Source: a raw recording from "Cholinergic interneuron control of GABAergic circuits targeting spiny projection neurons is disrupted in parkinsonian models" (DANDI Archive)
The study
The authors compare striatal circuits of healthy and Parkinson's-model mice, asking how cholinergic interneurons, which release acetylcholine, influence GABAergic interneurons that regulate spiny projection neurons.

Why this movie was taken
It is one of many repeated trials made to measure electrically evoked acetylcholine release in control and model mice; it was not chosen for what it shows. This is a Parkinson's-model mouse (male C57BL/6; keywords say dopamine depletion), mouse 1, slice 1, field 1, trial 3. A live 280 µm sagittal slice of striatum is imaged by two-photon microscopy (920 nm). GRAB-ACh3.0 is a membrane sensor that brightens on binding extracellular acetylcholine. Left: fluorescence, fixed contrast. Right: dF/F against the 3 s before the pulse, black -20% to white +150%, same scale in every clip. The field is a disc 50 µm across (0.13 µm raw pixels, enlarged 3x); black corners and central dot are unscanned. 240 frames cover 0 to 12.28 s, about 51 ms apart. One electrical pulse is logged at 4.95 s, from a bipolar electrode outside the field. Frames are smoothed over 3 frames and in space, so onset is slightly blurred; flicker is photon noise. Motion and bleaching are uncorrected. Any drug in this trial is not stated; no structures are labelled.

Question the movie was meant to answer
Does the acetylcholine signal change around a single electrical pulse in this slice, and if so when, where, how much and for how long?

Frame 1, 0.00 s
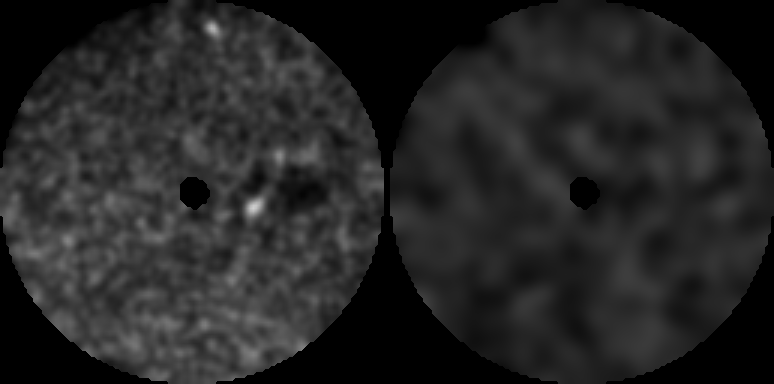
Striatal neuropil at rest fills this field: a felt of axons, dendrites and glial processes in which sparse cholinergic interneurons, typically 1-2% of striatal neurons, supply most of the acetylcholine through very dense axonal arbors. In slices these cells often fire spontaneously at a few hertz, and acetylcholinesterase clears what they release quickly, so ambient acetylcholine reflects a balance of release and breakdown. Acetylcholine excites several GABAergic interneurons through nicotinic receptors, and these in turn inhibit spiny projection neurons (PMC9142149); muscarinic M2/M4 autoreceptors restrain further release. Dopamine normally inhibits cholinergic interneurons through D2 receptors, a brake that should be weakened in this dopamine-depleted model.

The coming pulse should depolarise cholinergic axons directly, and perhaps also recruit the interneurons through glutamatergic inputs, testing how much acetylcholine one synchronous volley releases.

For now, GRAB-ACh3.0 on membranes gives a fine-grained, fairly even fluorescence, as expected of many intermingled processes too thin to resolve. A dark patch a few micrometres wide is probably a cell body or other profile lacking sensor; the bright spots beside it and near the edge could be sensor-rich membrane or autofluorescent material. The whole field sits about 5% above the later reference level, an even offset that could be bleaching not yet run its course. Local mottling is within photon noise, so no release event stands out, though tonic acetylcholine could still be present.

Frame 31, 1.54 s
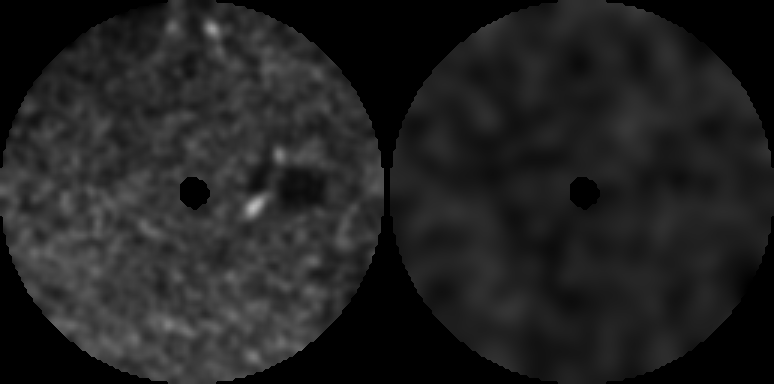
The resting neuropil shows no release event over these 1.5 s: the faint patches of GRAB-ACh3.0 change are rearranged from one sampled moment to the next, and none persists or spreads. Beneath them the whole field dims smoothly by about 5%, most of it in the first second. Tissue that holds little fine-grained neuropil signal, such as the bright spots and the dark profile, does not escape the loss, which suits initial bleaching better than a fall in ambient acetylcholine.

This quiet does not mean the cholinergic interneurons are silent. Their spontaneous spikes, if present here, are probably not synchronised across the many overlapping arbors, and acetylcholinesterase would keep each small release brief and local, so the sensor could average them into a flat signal. A steady tonic level would also be hidden, because change is measured against this slice's own baseline.

The dark profile and its bright neighbours stay in place, so the tissue is stable enough for a later rise to be read as sensor signal rather than drift.

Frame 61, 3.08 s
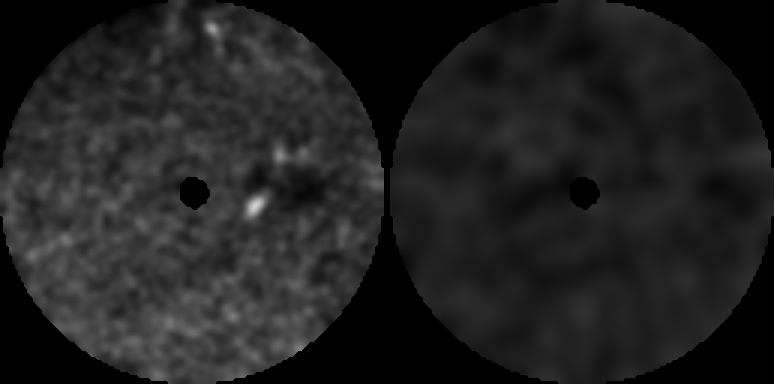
The neuropil remains at rest, with no acetylcholine transient rising above the noise from 1.54 to 3.08 s. Faint patches of GRAB-ACh3.0 change appear in one sampled moment and are gone or elsewhere in the next, as photon noise would be. In other preparations this sensor takes several hundred milliseconds to dim after acetylcholine is removed, so a large synchronous release across the field should have lingered through more than one of these moments. The cholinergic arbors therefore probably did not fire a strong joint volley here, even though dopamine depletion should have weakened their D2 brake. Small asynchronous releases, cut short by acetylcholinesterase, could still go unseen.

From about 1.95 s the tissue is also supplying its own reference, so a mean change near zero is partly built in and cannot reveal the tonic level. The possible slight dimming noted earlier has not grown into a clear trend.

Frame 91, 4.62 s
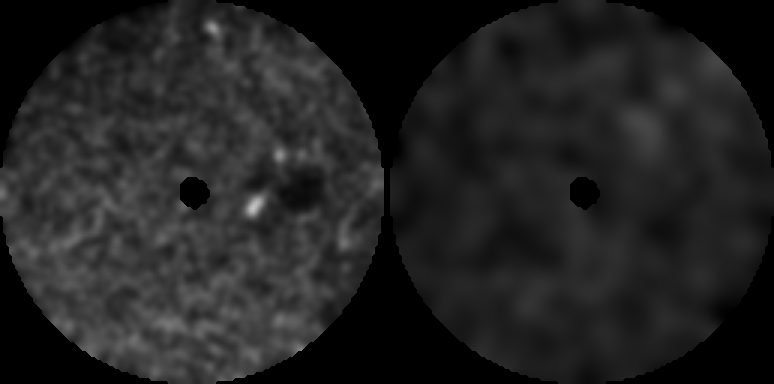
The neuropil is still at rest a third of a second before the pulse, and no field-wide acetylcholine transient develops. At 4.62 s, GRAB-ACh3.0 brightens faintly over a patch about 5 µm wide near the dark profile, roughly 20% above baseline. The patch builds over the preceding 0.1-0.2 s, whereas a sensor answering a local release should jump and then fade. Flecks as strong come and go elsewhere in the baseline, so photon noise, stretched over neighbouring scans by the smoothing, is the likelier cause. It also precedes the pulse by more than the smoothing could blur, so it is not an evoked response.

The field's mean wavers by only about 2% in either direction, and the dark profile keeps its place. The cholinergic axons therefore meet the pulse from a steady baseline, against which a synchronous release should stand out.

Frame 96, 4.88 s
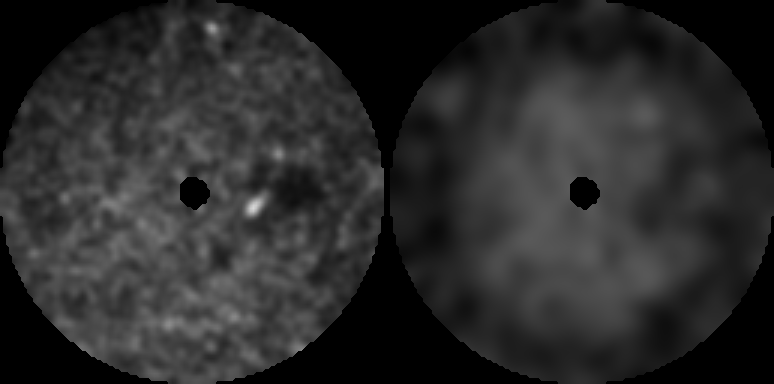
The cholinergic axons now appear to be releasing acetylcholine together, caught at its very onset. GRAB-ACh3.0 stays at baseline through 4.83 s, then at 4.88 s rises by roughly 30-40% across a broad central region of neuropil. Although labelled before the 4.95 s pulse, this moment blends in the following scan, which spans the pulse, so the rise is most likely evoked rather than spontaneous. Blending also dilutes it, so the true jump is probably larger.

So broad and abrupt a rise suits near-simultaneous release from many varicosities on overlapping arbors, probably axons fired directly by the pulse. The rise is centred on the unscanned dot with a dim rim, which suggests a spiral scan that reached the rim before the pulse and the centre after it. It should not be read as a central source or an outward-spreading wave.

The 4.62 s patch faded within about 0.1 s, which favours noise over local release.

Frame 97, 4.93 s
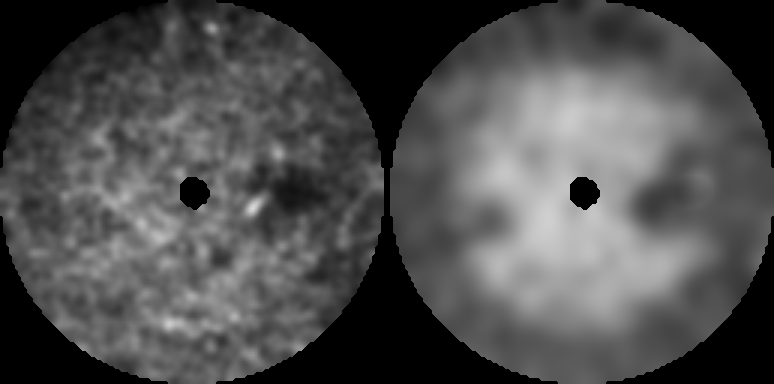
The cholinergic axons' synchronous release is now unmistakable, with acetylcholine reaching sensor-bearing membranes throughout the field. GRAB-ACh3.0 climbs to about 100% above baseline over most of the central neuropil, and the resting fluorescence itself visibly brightens. The increase is more than double that of one scan earlier. Part of that is the time smoothing admitting more post-pulse signal, but the sensor is probably also still filling as acetylcholine spreads from many varicosities.

The rim now stands at roughly 30-40%, about where the centre was one scan ago. That lag supports the scan-order explanation and argues against weaker release at the edge.

Two patches a few micrometres wide respond much less. One includes the bright spot beside the dark profile, which barely brightens, making autofluorescent material more likely than sensor-rich membrane. The other, on the opposite side of the centre, may be a profile with little responsive sensor; neither need be a region without release.

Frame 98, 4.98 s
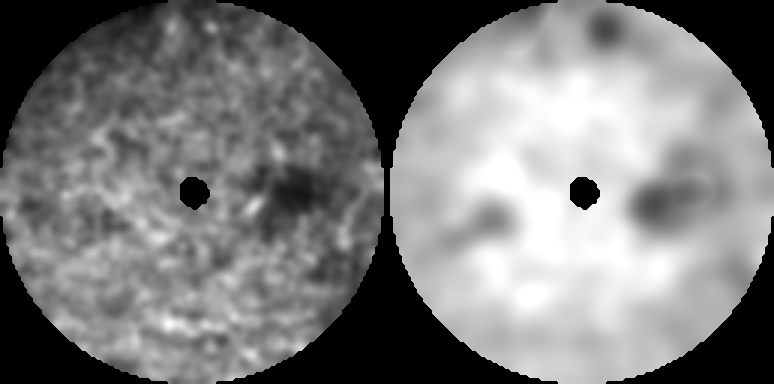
The cholinergic axons have flooded the whole field with acetylcholine within about 0.1 s of one pulse. GRAB-ACh3.0 averages about 115% above baseline across the field and 135% near the centre, with only the brightest few per cent of tissue at the display's +150% limit. The rim has climbed to roughly 100%, where the centre stood one scan ago. Smoothing probably still mixes one pre-pulse scan into the rim, enough to explain the remaining difference without weaker release there.

Much of the apparent climb comes from that smoothing. With it undone, each part of the field gains most of its increase in the first scan to sample it after the pulse, about 30-35 ms later, so release and sensor binding are faster than the movie makes them look. Neither M2/M4 autoreceptors nor acetylcholinesterase shows a visible effect yet.

Low-response spots stand out against the responding membrane. The bright spots beside the dark profile and near the edge gain only about 30-40%, which favours autofluorescence diluting the fractional change. The opposite patch reaches about 70% and has a short extension, perhaps a sensor-poor or unresponsive cell or process.

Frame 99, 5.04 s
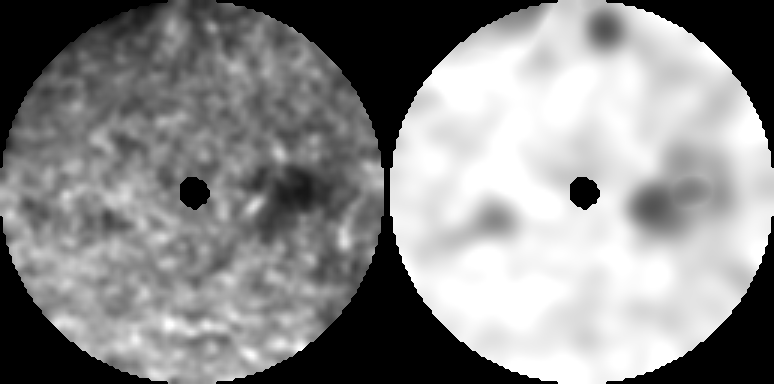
The acetylcholine released by the volley now occupies sensor across essentially the whole field, and the response is at its peak, about 0.1 s after the pulse. In GRAB-ACh3.0, the rim has risen from about 100% to 130-135% above baseline, level with the centre. This supports equal release at the edge and the scan-order explanation for its lag.

The field averages about 131%. Only about a sixth of it touches the display's limit, so clipping barely hides the mean. Inner neuropil has stopped rising, and the low-response patches on either side of the centre have barely changed, at about 40% and 75%. Membrane just beside the unscanned dot even looks slightly dimmer, at about 115%. That could be noise or the first sign of decline.

The smoothing should now cover only post-pulse scans, so this levelling probably reflects sensor binding approaching balance with unbinding as acetylcholinesterase removes transmitter, or partial sensor saturation. A plateau in the sensor need not mean that free acetylcholine is still high.

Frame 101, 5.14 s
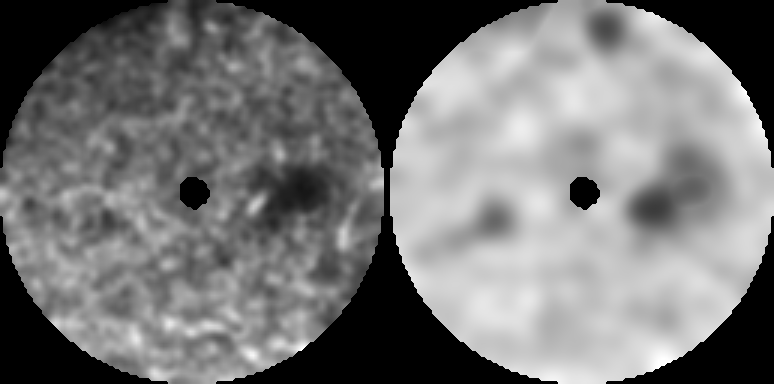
The neuropil has passed its acetylcholine peak, and clearance now outweighs any continuing release, less than 0.2 s after the pulse. GRAB-ACh3.0 slips from a field average of about 131% to 122% at 5.09 s and 106% at 5.14 s. Unclipped low-response patches fall too, from about 40% to 25% and 75% to 55%, so the decline is real. It also supports reading the earlier dimming beside the unscanned dot as the start of decay.

Acetylcholinesterase is probably removing transmitter throughout the neuropil, since dimming is broad rather than retreating from one source. Free acetylcholine may already be much lower, with the sensor's unbinding setting the visible pace. The brief peak argues against prolonged saturation. M2/M4 autoreceptors could help prevent further release, but this decay alone cannot show it.

A thin curved process near the rim, about 6 µm long, now stands out because its membrane was already brighter at rest and brightens by about the same fraction as its surroundings. It is probably a neurite or glial process rich in sensor, not a release hot spot. The rim is slightly brighter in places, as expected if each scan samples it earlier.

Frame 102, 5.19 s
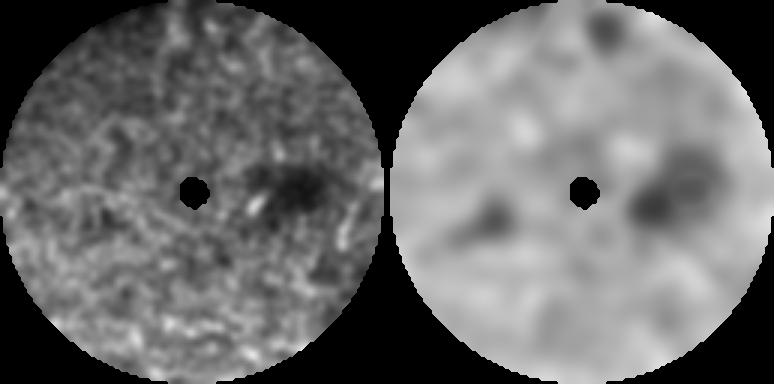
The neuropil keeps clearing its acetylcholine signal across the whole field, a quarter of a second after the pulse. GRAB-ACh3.0 falls from about 106% to roughly 91% above baseline in one scan. If that pace held, the decay would have a time constant of about 0.3 s. The sensor's own unbinding takes a few hundred milliseconds in other preparations, so it probably sets much of this pace. Clearance contributes too: in striatal slices, a drug that inhibits acetylcholinesterase prolongs this sensor's response to a single pulse (PMC13449880). The remaining brightness may therefore be largely a memory of the volley.

The decline is nearly uniform, with the rim about a tenth brighter, so no local source appears to be sustaining release. A few small patches still near 120-130% could be slower clearance, but consecutive moments share scans, so noise could persist just as well.

The dark profile shows only about 40%, partly because the change map damps dim tissue; its own faint fluorescence has risen by more, perhaps 70%. This fits a cell body with little sensor, lit by out-of-focus membrane around it.

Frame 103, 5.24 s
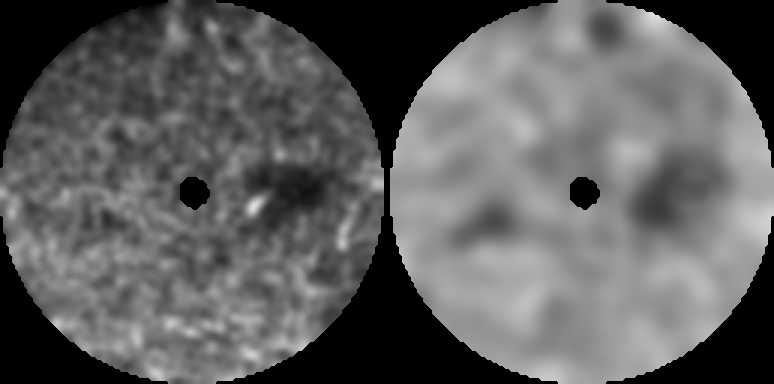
The neuropil continues to lose its acetylcholine signal, still without any sign of a second release about 0.3 s after the pulse. GRAB-ACh3.0 falls from about 91% to 77% above baseline on average. The drop is slightly smaller than in the preceding scan, yet proportionally similar, as expected if bound sensor is emptying at a roughly constant fractional rate. From 5.14 s the fall suggests a time constant near 0.3 s, so the sensor's unbinding probably still sets much of the pace while acetylcholinesterase keeps transmitter from rebinding.

The dark profile and its bright neighbour change little, at about 38% and 24%. Their expected proportional losses are only a few percent, so this does not show slower clearance there.

Small brighter patches dim with their surroundings, and a spot near 130% at the edge is new and probably noise. Neither makes a convincing case for sustained local release.

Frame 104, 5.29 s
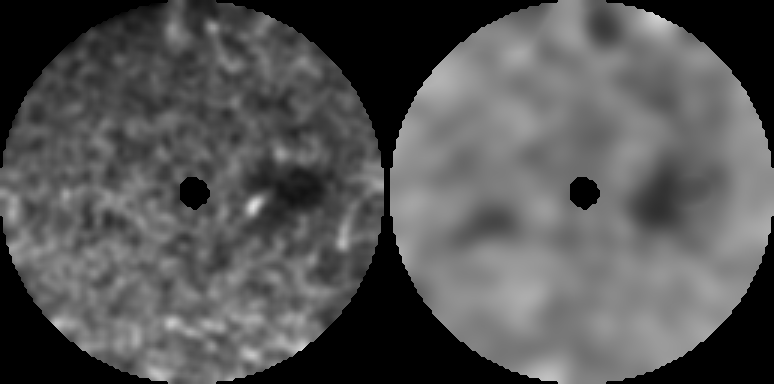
The neuropil has now lost half of its peak acetylcholine signal, about a third of a second after the pulse. GRAB-ACh3.0 falls from 77% to 65% above baseline on average, about the same fractional loss as before. From its field-wide peak of about 131% near 5.04 s, the signal took 0.25 s to halve. Steady proportional decay still fits sensor unbinding with little fresh transmitter, so the free acetylcholine acting on nicotinic receptors of GABAergic interneurons was probably briefer than this trace. Their response is not measured here.

The bright patch between the centre and the rim has nearly merged with its surroundings, and the edge spot has dimmed, so neither looks like prolonged release. The low-response patch opposite the dark profile is near 30%, consistent with little responsive sensor there. No rebound release is visible.

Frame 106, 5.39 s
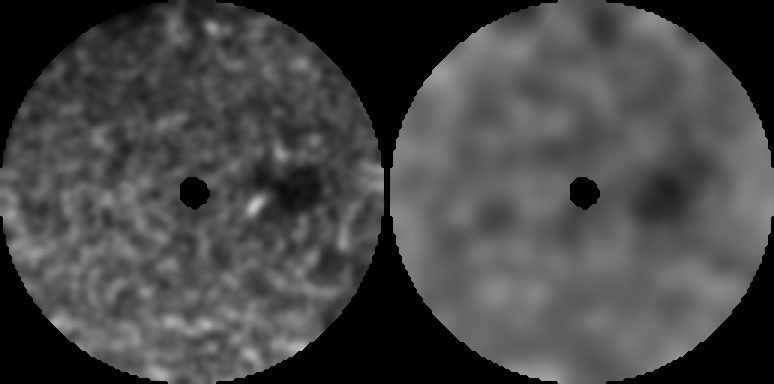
The neuropil keeps shedding its acetylcholine signal, and by about 0.44 s after the pulse about a third of the peak remains. GRAB-ACh3.0 falls from 65% above baseline to about 55% at 5.34 s and 46% at 5.39 s. These steps are smaller in absolute terms, but the fractional loss still fits a time constant near 0.3 s. One steady rate over several scans is what sensor unbinding would give if acetylcholinesterase is preventing most rebinding, though slow removal of residual transmitter could look similar.

The low-response patch opposite the dark profile hardly changes, at about 25%, so its contrast fades mainly because the responsive membrane around it is emptying. The tissue between the dark profile and its bright neighbour is down to about 5%, a dip within its noise. The rim stays slightly brighter, as its earlier sampling predicts. No patch reverses the decline convincingly, so neither a rebound volley nor a lasting local source is evident.

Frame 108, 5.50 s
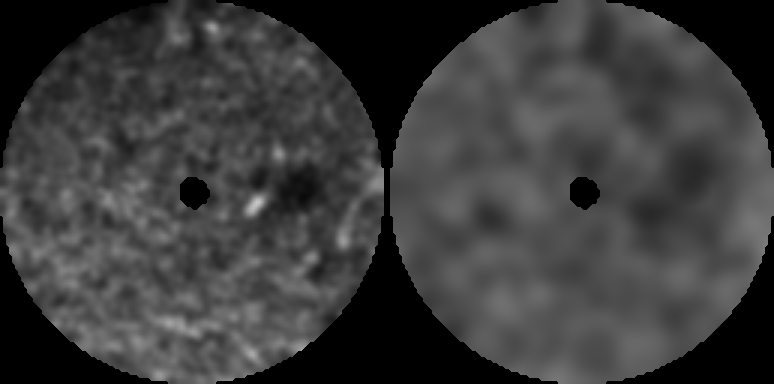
The neuropil is still emptying its acetylcholine signal about 0.55 s after the pulse, with roughly a quarter of the peak left. GRAB-ACh3.0 falls from 46% above baseline to about 39% at 5.45 s and 33% at 5.50 s, so the time constant stays near 0.3 s. No slower tail has emerged yet, though a small one would still be hidden beneath the main decay.

The rim's excess has mostly faded into the mottling, as expected if it came from scan order: a fixed sampling lag matters less as the decay flattens. The low-response patch opposite the dark profile drops to about 15%, so it does carry some signal, perhaps from out-of-focus membrane.

Where the signal settles will be informative. In other work, cholinergic interneurons pause for roughly 0.6-0.7 s after a spike or two evoked by thalamic input (PMC12187130); a dip below baseline could suggest lost tonic release, but bleaching would mimic it.

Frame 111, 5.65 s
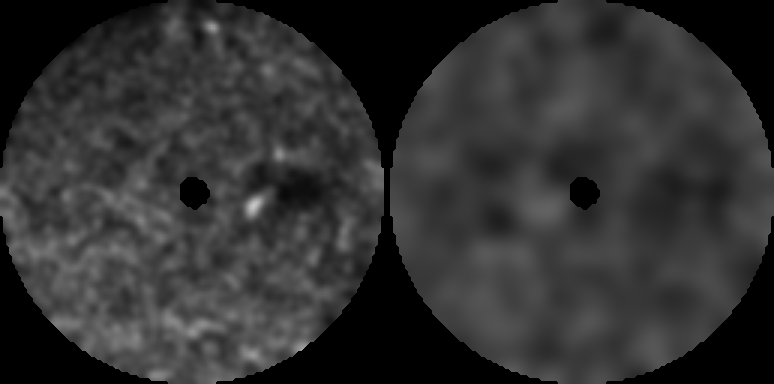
The neuropil has nearly finished clearing the evoked acetylcholine signal, about 0.7 s after the pulse. GRAB-ACh3.0 slides from roughly 30-35% above baseline to about 20% across most of the field, a fractional loss that still gives a time constant near 0.3 s. The decay has therefore kept almost one pace since its early phase, as expected if sensor unbinding dominates and acetylcholinesterase leaves little transmitter to rebind.

The dark profile and nearby tissue are within about 5% of baseline, as is the low-response patch opposite. They seem to finish first mainly because they started lower, not because acetylcholine is removed faster there.

A small patch beside the unscanned dot stands near 30-35% at 5.60 and 5.65 s. These moments share scans, so noise is as likely as local release. There is neither a rebound volley nor a general dip below baseline, so a pause in tonic release cannot yet be judged.

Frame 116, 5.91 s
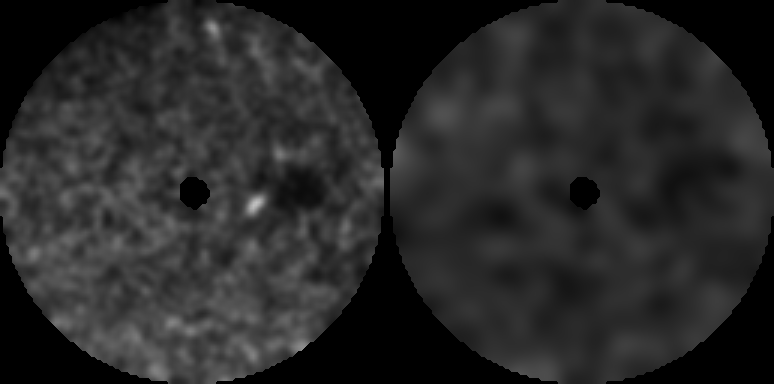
The neuropil is almost back to rest about 0.95 s after the pulse, with only around a twentieth of its visible peak acetylcholine signal left. GRAB-ACh3.0 falls from roughly 20% above baseline to about 15% at 5.75 s and 5-10% at 5.91 s, much as a time constant near 0.3 s predicts. The decay therefore shows no obvious slow tail down to nearly the noise level, so acetylcholinesterase has probably kept pace with any late asynchronous release, while the sensor's unbinding sets the visible rate.

The patch beside the unscanned dot fades into its surroundings by 5.70-5.75 s, which favours noise over local release. Faint spots near the rim at 5.86 and 5.91 s are no more convincing.

The dark profile and the low-response patch opposite sit at or a few percent below baseline, within noise. The wider field has not dipped, so a pause in tonic release is still neither shown nor excluded.

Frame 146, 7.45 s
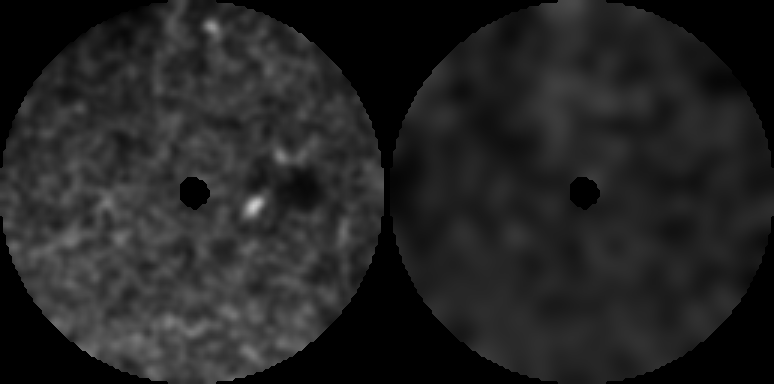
The neuropil comes close to its resting acetylcholine level, but more slowly at the end than the main decay predicts. A decay of 0.3 s should have left under 1% by 6.6 s; instead GRAB-ACh3.0 averages about 6% above baseline at 6.2 s, still 4-5% from 6.3 to 7.0 s, and about 3% at 7.45 s. This small tail is strongest where the volley response was strongest and nearly absent in the low-response patches, so it is probably carried by responsive sensor. A little lingering transmitter, asynchronous release, raised tonic firing or a slowly unbinding fraction of sensor could each produce it. No rebound volley or second large release appears.

No field-wide dip follows, so a long, deep loss of tonic release is unlikely if tonic acetylcholine was enough to register here. A pause of a few hundred milliseconds, as reported for cholinergic interneurons elsewhere, could have been hidden beneath the sensor's slow decay.

Small patches near the rim reach about 25% at 6.94 and 7.19 s, but they lie a few micrometres apart, which favours noise over one persistent release site.

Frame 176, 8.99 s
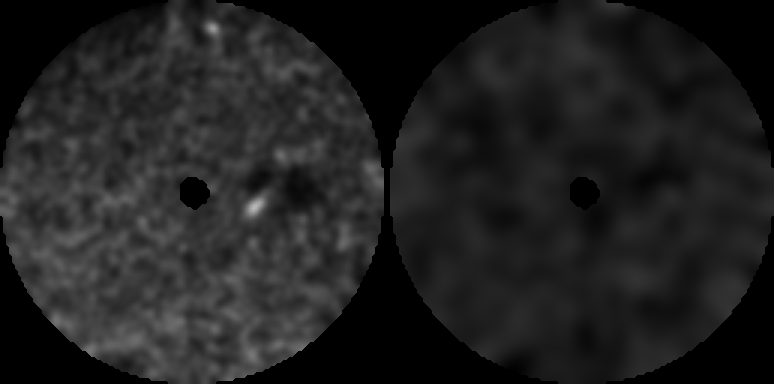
The neuropil releases a second, much smaller pulse of acetylcholine about 3.1 s after the stimulus, or so its sensor suggests. From a level near 1% above baseline at 8.02 s, GRAB-ACh3.0 climbs within about 0.15 s to a field average of 8% at 8.17 s, then falls steadily to 3% at 8.43 s and baseline by about 8.6 s. The rise is as quick as the smoothing allows, and the fall, with a time constant near 0.2-0.25 s, resembles the evoked decay at roughly a fifteenth of its size. No other moment away from the stimulus comes near it.

It involves centre and rim together, unevenly, with broad areas at 10-25%, and it is not clearly detectable in the bright spots and other low-response tissue. A few cholinergic interneurons firing together, without any logged pulse, would produce this: a partial volley spread over overlapping arbors. With one event, a brief change in illumination or focus cannot be fully excluded, but neither should decay like the sensor, and the dark profile and its bright neighbour hold their places.

By 8.99 s the tissue lies at or about 1% below baseline, too slight to show lost tonic release.

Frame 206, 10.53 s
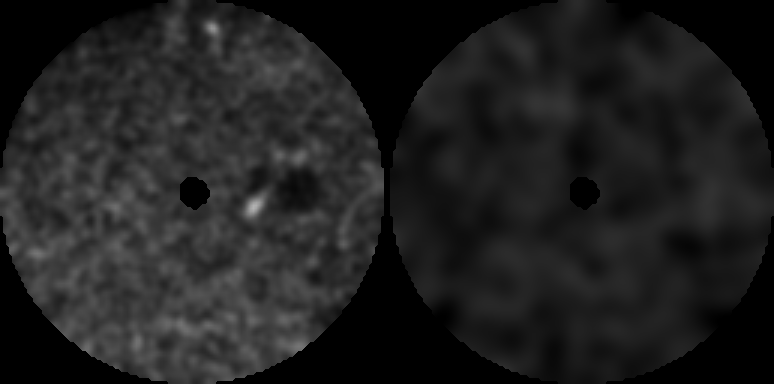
The neuropil stays at rest through 10.53 s, about 5.6 s after the pulse, with no further acetylcholine release. GRAB-ACh3.0 slips to about 4% below baseline near 9.9 s and is back within 2% by 10.5 s, while its faint patches rearrange between sampled moments. A field-wide release of more than about 3% should have shown as a step and decay in the average, and none appears. Smaller or more local releases could be missed, so the cholinergic interneurons need not be silent.

The small release at 8.1-8.2 s is not repeated here, so any spontaneous cooperation among the interneurons is occasional rather than rhythmic on this timescale.

The slight deficit wavers for seconds without clearly deepening. That suits mild bleaching better than a cholinergic pause, which elsewhere lasts hundreds of milliseconds, though slightly lower tonic release cannot be excluded. The dark profile and its bright neighbour keep their places, so drift is an unlikely cause.

